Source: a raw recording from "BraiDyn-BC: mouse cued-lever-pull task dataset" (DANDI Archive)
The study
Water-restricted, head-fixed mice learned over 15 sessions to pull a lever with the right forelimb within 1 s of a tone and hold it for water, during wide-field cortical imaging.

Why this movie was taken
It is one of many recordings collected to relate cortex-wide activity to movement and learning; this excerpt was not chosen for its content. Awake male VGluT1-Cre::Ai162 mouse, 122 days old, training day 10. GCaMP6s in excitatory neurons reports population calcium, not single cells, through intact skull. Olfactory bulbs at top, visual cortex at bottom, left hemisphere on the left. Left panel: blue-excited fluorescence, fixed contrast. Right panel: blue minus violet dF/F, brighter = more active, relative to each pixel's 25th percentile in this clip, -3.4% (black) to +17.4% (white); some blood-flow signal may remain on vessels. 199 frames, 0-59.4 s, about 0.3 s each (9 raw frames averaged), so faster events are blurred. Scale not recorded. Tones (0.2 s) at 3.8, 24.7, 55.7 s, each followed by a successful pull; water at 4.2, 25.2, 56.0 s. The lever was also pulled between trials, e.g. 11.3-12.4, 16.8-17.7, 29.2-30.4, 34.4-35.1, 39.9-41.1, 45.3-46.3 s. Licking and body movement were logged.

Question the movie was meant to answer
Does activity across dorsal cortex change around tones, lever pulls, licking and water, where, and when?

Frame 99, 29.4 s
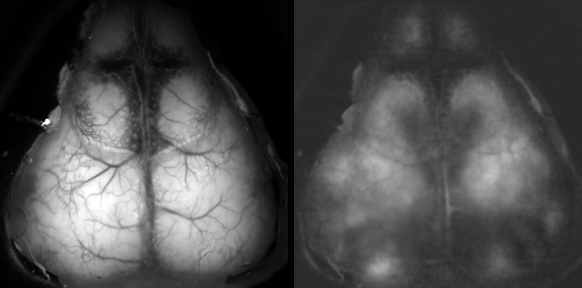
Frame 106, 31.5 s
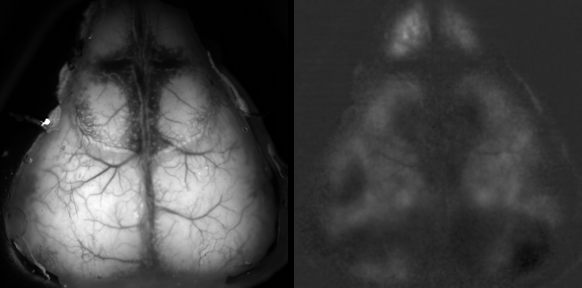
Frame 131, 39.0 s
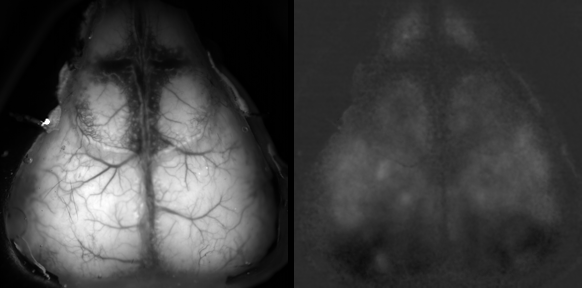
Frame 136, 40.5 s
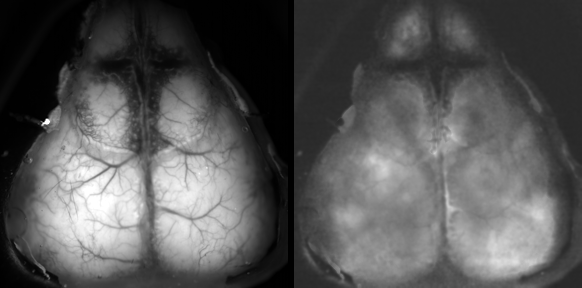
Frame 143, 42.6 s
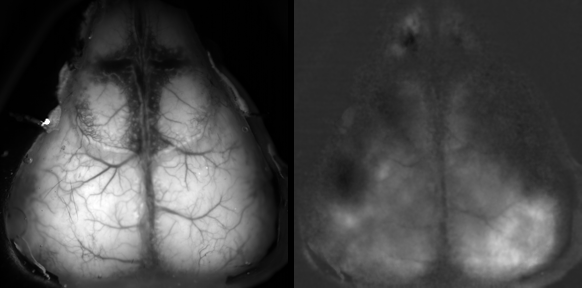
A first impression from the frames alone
Pulls recur about every 5.3 s, and the third tone lands on the beat. The main logged pulls start at 29.2, 34.4, 39.9, 45.3 and 50.6 s, then about 55.9 s in the tone trial: intervals of 5.2-5.5 s, leaving out brief extra pulls (such as 41.4 and 47.1 s). Sensorimotor cortex shows matching lulls near 33.9, 37.2, 44.1, 49.2 and 52.5-55.5 s. The third 'cued' pull therefore arrives when a self-paced pull was due, so its fast onset may owe little to the tone. The mouse may be timing attempts, or a slow arousal rhythm may gate them (both inference). The earlier pulls are less regular, and six starts are few.

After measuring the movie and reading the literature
Five-second pulling rhythm mostly fits task timing
In one minute of one mouse, a run of lever pulls about five seconds apart matches the task's built-in wait after each pull, so a tone landing "on the beat" is expected; the mouse may have learned that wait, but many of its extra pulls came sooner and a minute is too short to show it.

The decisive tests, a whole-session interval distribution, reaction time against phase, and pupil size, cannot be run here, and the cortical rhythm test came out against this movie: sensorimotor dF/F is no more periodic than autocorrelated noise (p 0.36 late, 0.67 whole), though the same test passes on days 2 and 3 of this mouse.

The late pulls are as described. Five of five intervals from 29.2 to 55.9 s are 5.2-5.5 s, and cortex brightens with them. That holds only if pulls at 41.4 and 47.1 s are left out; a fixed bout rule gives 5.3-9.3 s over the clip, CV 0.25. Regular pulling repeats in 1 of 5 other movies, the same mouse on day 2 (ten bouts, CV 0.08), and not in the other three mice, whose merged logs test it poorly.

The task explains where tones fall. A pull while waiting adds another 3-4 s before the next tone. In 8 of 8 testable tones for this mouse the lag after release was 4.2-4.9 s, and the third tone, at 4.6 s, is typical. Landing "on the beat" is therefore expected. These lags exceed the stated 3-4 s, which I cannot explain.

The uncued pulls need something more. Simulation requires about 3 s of withholding, and over the main clip bout timing follows release rather than onset (slope 0.92, 8 intervals). So the mouse may have learned roughly the wait. But 19 of 32 uncued pulls in its three movies came within 3 s of the last release, the slope is not seen on day 2, and the late run is tighter from onset. Learned waiting is an inference about bouts in one mouse, at about 60%.

That the cued pull owes little to the tone is disfavoured. Pulls followed 11 of 14 same-mouse tones, all at 0.1-0.4 s, and dF/F rose after 14 of 14. Against this, the three missed tones came with licking, two of those rises are within the event-free 99th percentile, and a very precise clock is compatible with the three tones it can address (p 0.37). The third tone alone cannot decide.

Pull times are logged, so averaging and projection cannot make the pull rhythm; choosing one minute of 30 could flatter it. The nearest known work, PMC9671502, already reports learned lockout timing and slow cortical oscillations tied to repeated pulls; PMC12005370 covers anticipatory responding. Only an instance in a cued task with a reset is left as new.

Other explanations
(a) Clock started by the main pull's onset, ignoring brief pulls (about 7%). For: late CV 0.02; day 2 SD slightly lower from onset. Against: whole-clip slope 0.92 and SD 1.59 against 0.58; post hoc choice of pulls.

(b) Slow arousal or cortical rhythm gating attempts (about 8%). For: published relation of pulls to slow-oscillation phase (PMC9671502). Against: main dF/F not above AR(2) noise; on day 3 the period matches the tones. Pupil unavailable.

(c) Chance and selection for the CV of 0.02 in the main movie (about 25%); less likely for the 5-6 s spacing, given day 2, but that is one mouse.

(d) The third cued pull was self-paced (about 20% for that trial). For: expected at 50.6+5.3=55.9 s, as observed. Against: dF/F was low before the tone and rose from the 55.8 s frame. Main uncued pulls reach 20% of the rise at median -0.3 s (7 pulls), cued at 0.0 s (3); day 2 shows -0.1 against 0.0 s (5 and 5), so this does not hold up.

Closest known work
Nearest: PMC9671502 (opened, passages). Head-fixed mice pull a lever under wide-field calcium imaging with a 3 s lockout; four of six learned it (peaks at 3 s in inter-pull intervals); pulls fall at narrow phases of slow oscillations, single-trial peak frequencies ~0.1-0.5 Hz; the authors say oscillations are likely enforced by repetitive recent pulls. Same: learned waiting under a lockout, repeated pulls and slow cortical rhythm. Differs: no tones. Left as new: only an instance in a tone-cued task with a reset, in one mouse.

PMC13746218 / PMC13738511 (both opened, abstract only): phase of a mode found at rest predicts pulling after a randomly timed cue. Differs: resting mode, not time since the last pull.

PMC12005370 (opened, passages): rats make anticipatory releases in a cued lever task and self-time a fixed delay; different task, no wide-field imaging.

PMC12307678 (opened): source of the rule.

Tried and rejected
0.19 Hz spectral peak as a rhythm in the main movie: several similar peaks, autocorrelation p 0.36-0.67, while days 2 and 3 pass the same test. Reaction time against time since last pull: r = -0.39, 7 tones, uninformative. Earlier cortical rise before uncued pulls: main only. Random puller without withholding: does not give the regularity. Onset clock: against in main, undecided on day 2. Withholding as a general habit: rejected, 19 of 32 uncued same-mouse pulls came within 3 s. Pupil and whole-session log unavailable.

